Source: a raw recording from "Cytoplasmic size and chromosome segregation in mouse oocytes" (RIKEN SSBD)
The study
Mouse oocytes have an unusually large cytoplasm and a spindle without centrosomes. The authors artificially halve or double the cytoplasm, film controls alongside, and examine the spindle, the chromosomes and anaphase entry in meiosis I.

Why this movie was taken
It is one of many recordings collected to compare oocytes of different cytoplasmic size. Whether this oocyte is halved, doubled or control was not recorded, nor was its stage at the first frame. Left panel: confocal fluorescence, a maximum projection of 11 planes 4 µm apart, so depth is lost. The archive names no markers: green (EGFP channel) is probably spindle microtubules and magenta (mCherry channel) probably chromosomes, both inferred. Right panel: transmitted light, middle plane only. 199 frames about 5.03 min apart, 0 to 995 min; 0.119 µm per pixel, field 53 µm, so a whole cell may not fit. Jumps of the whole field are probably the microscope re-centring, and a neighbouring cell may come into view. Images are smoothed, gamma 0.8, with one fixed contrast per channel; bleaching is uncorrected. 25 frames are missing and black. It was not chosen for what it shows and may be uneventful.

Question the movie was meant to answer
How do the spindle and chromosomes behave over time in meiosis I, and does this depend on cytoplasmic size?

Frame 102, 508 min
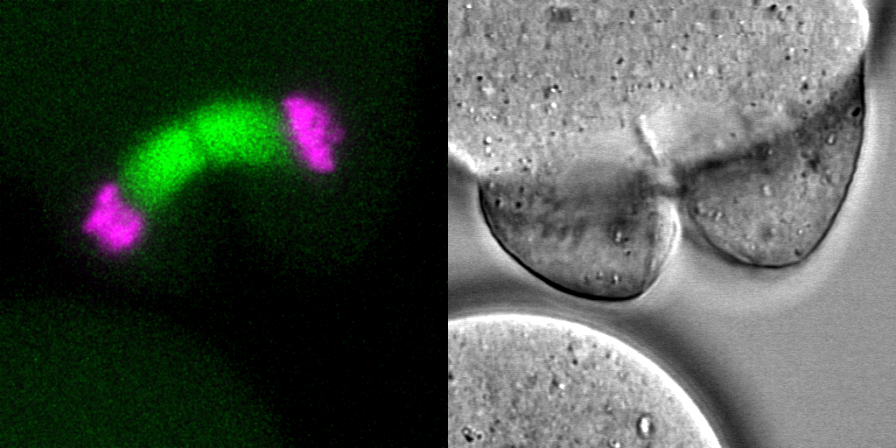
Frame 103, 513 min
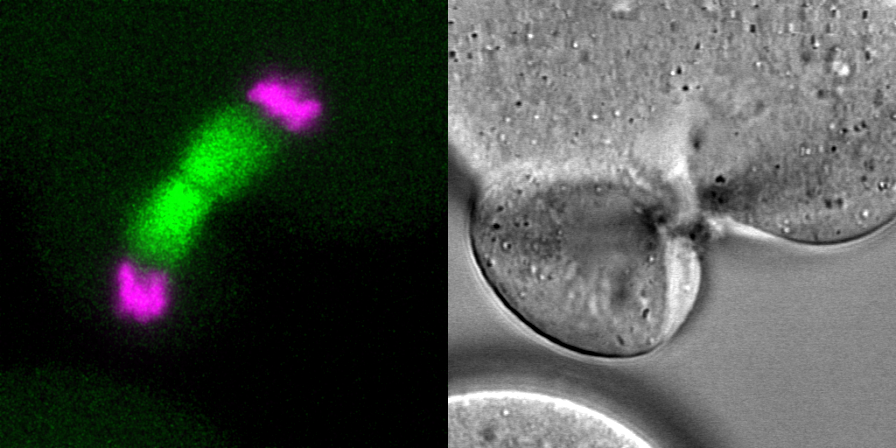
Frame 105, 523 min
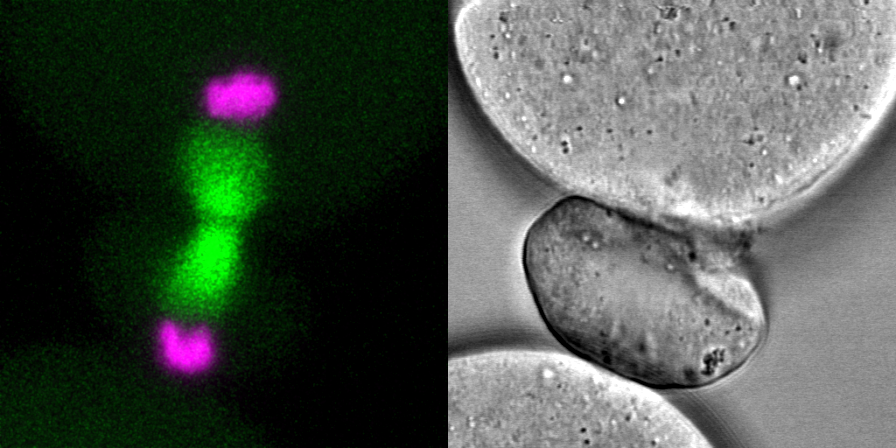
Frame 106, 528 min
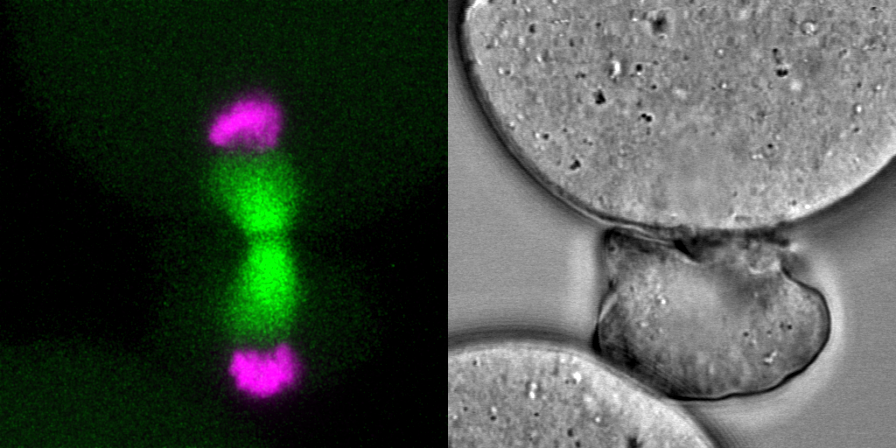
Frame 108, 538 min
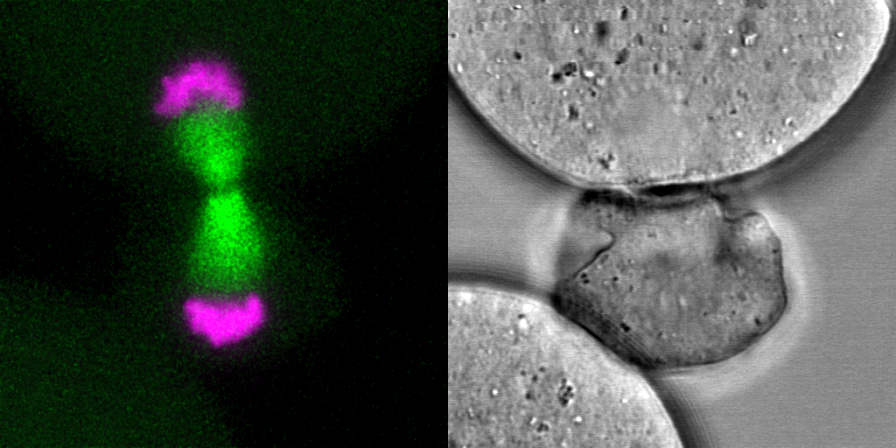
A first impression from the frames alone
Meiosis I cytokinesis starts with two lobes and is rescued into one polar body. Frames: the metaphase I spindle lies nearly parallel to the nearby cortex (482-488 min). At 508 min an arched anaphase spindle spans two similar lobes, each with a chromosome set, with a furrow opposite the midzone. Within 5-15 min one lobe flattens back, the spindle swings and straightens, and only one polar body remains. Knowledge: meiosis I spindles usually reach the cortex end-on; one of two protrusions collapsing is described for parallel spindles in anaphase II (PMC8448345). Inference: a spindle 24-30 µm long in a cell about 58 µm wide may lack room or time to turn end-on, and a late cortical mechanism restores asymmetry. The size link is a guess, since the size class is unknown.

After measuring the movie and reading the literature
Two bulges form before one polar body
In one mouse oocyte whose dividing spindle lay along the cell surface, two bulges formed side by side, then one sank back as the spindle swung round to make a single polar body; in one sister recording both bulges were taken back and the cell kept all its chromosomes.

What is untested comes first: there is no actin, myosin or membrane marker, no perturbation, no 3D, no known size class and no end-on control, so forces and cause are inferred.

The event itself is real. In the main oocyte the meiosis I spindle lies almost flat under the surface, tilted 1-9 degrees in frames 93-98, about 10 um from the cortex. Anaphase begins around missing frame 99. In frames 100-102 the spindle arches and two nearly equal lobes bulge out, with a cleft over the midzone. Both hold green cytoplasm. Within 5-15 min the right lobe flattens. Measured against the cell's own outline, the spindle turns from 1 to 87 degrees by frame 106, so rolling of the cell does not explain it; the intermediate fits are rough. One polar body remains and oocyte chromatin signal falls to 0.57 of its earlier level. One correction: the right chromosome set sits at the base of its lobe rather than inside it. Projection cannot create the two outlines, which are in one transmitted-light plane, but could hide a join between them.

Two lobes occur in 3 of 4 movies, two clear and one weaker. In 4_2_L28 both chromosome sets enter large lobes, neither lobe wins, and both are taken back. Chromatin afterwards is 1.19 times its metaphase I level (3266 before, 3886 after), against 0.57 and 0.41 in main and 1_31_L10, which made polar bodies. So that cell kept all its chromosomes, now on one spindle. Its tilt at onset could not be measured reliably. In 1_31_L10, inside its zona, two flattened blebs resolve into one polar body, but could be ordinary blebbing. In 12_19_L27 the key frames are missing.

The best reading is that a cortex-parallel spindle makes both sides bulge while the near midzone furrows between them, after which one side usually wins. The size link is not supported: the zona-enclosed cell fitted at about 70 um is equally parallel, although the two clearest cases are the smallest cells. Absence of the zona may enlarge the lobes.

Much of this is expected. Two protrusions with collapse of one are described in anaphase II, and one-sided furrowing with rotation in meiosis II. The nearest paper, PMC6168559, shows meiosis I non-perpendicular spindles furrowing early and recovering asymmetry when one pole anchors. What remains is the two-lobe form in meiosis I and one failed case. The source abstract does not mention it; the full text was unavailable.

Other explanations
1. Small cell size leaves no room to turn end-on (first reader): about 0.1 as main cause. For: the two clearest two-lobed cells are the smallest by fit (50-56 and 57-62 um). Against: the zona-enclosed 1_31_L10 (67-74 um) is equally parallel (0-5 deg) and shows two blebs; 12_19_L27 (63-70 um) is 2-17 deg. Size class unknown, n = 4: not refuted, not supported. 
2. Missing zona or handling enlarges the lobes: about 0.3 as a contributor to lobe size. For: large lobes only in the two cells with no visible zona, flat ones under a zona. Against: two blebs still form with a zona. 
3. Projection or focus illusion: under 0.05 for two outlines, about 0.15 that they are two parts of one ridge joined out of plane. Transmitted light is a single plane with separate outlines and green agrees, but the neck is not resolved in 3D. 
4. Whole-cell rolling explains the swing: under 0.05. Against: tilt relative to the cell outline changes from 1 to 87 deg. Rolling may add to it. 
5. Unrelated anaphase blebbing: about 0.1 for main, about 0.4 for the blebs of 1_31_L10 and 12_19_L27.

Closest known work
Nearest: PMC6168559 (opened). Same: mouse meiosis I, cortex-near non-perpendicular spindles, early furrow on the near side only (n = 11), rescue to asymmetric division when one pole anchors and protrudes (n = 13), near-symmetric cleavage when neither does. Different: the passages read do not describe two simultaneous lobes with one collapsing, or both being taken back; it places two empty protrusions in meiosis II and says it is unknown whether protrusion comes first in meiosis I. Its movies were not seen. 
PMC8448345 (opened): anaphase II; two protrusions, rotation, collapse of one. Same sequence, other division. 
PMC3179692 (opened): meiosis II, zona-free eggs; one-sided midzone furrow plus protrusion rotates the spindle. 
PMC7341875 (opened): meiosis I, Nampt depletion, membrane bulges and large polar bodies; no two-lobe collapse in passages read. 
PMC3690527 (opened): Cdc42 and polar-body protrusion; no two-lobe event in the passage read. 
Elbaz 2010 (reference title only in a check, not opened): ECT2 depletion blocks polar-body extrusion; a lead for the failed case. 
Left as new: two lobes with collapse of one seen in meiosis I, and one case in which both are taken back.

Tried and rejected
Not possible here: 3D membrane shape, actomyosin imaging or inhibition, size class, an end-on control. 
Chromosome elongation as an anaphase finder worked for onset but merged neighbours or polar bodies later. 
Against my reading or unusable: tilt in 4_2_L28 frames 88-97 ranges 2-76 deg as the spindle turns out of plane, so a parallel onset is not shown by measurement there. Tilt in 12_19_L27 reaches 17 deg. In 4_2_L28 frames 109-112 are missing, or one mass is out of view, so continuity there rests on neighbouring frames. Cortex fits in main frames 101-105 are poor, so the depths of the chromosome sets relative to the cortex in those frames are not used. 
Integrated chromatin is noisy (main metaphase I 3385-4432) and 1_31_L10 falls to 0.41, not 0.5; projection, bleaching and slight saturation in anaphase frames affect it, so it separates only 'about half' from 'all'. 
Lobe volume was not measured (single transmitted plane).

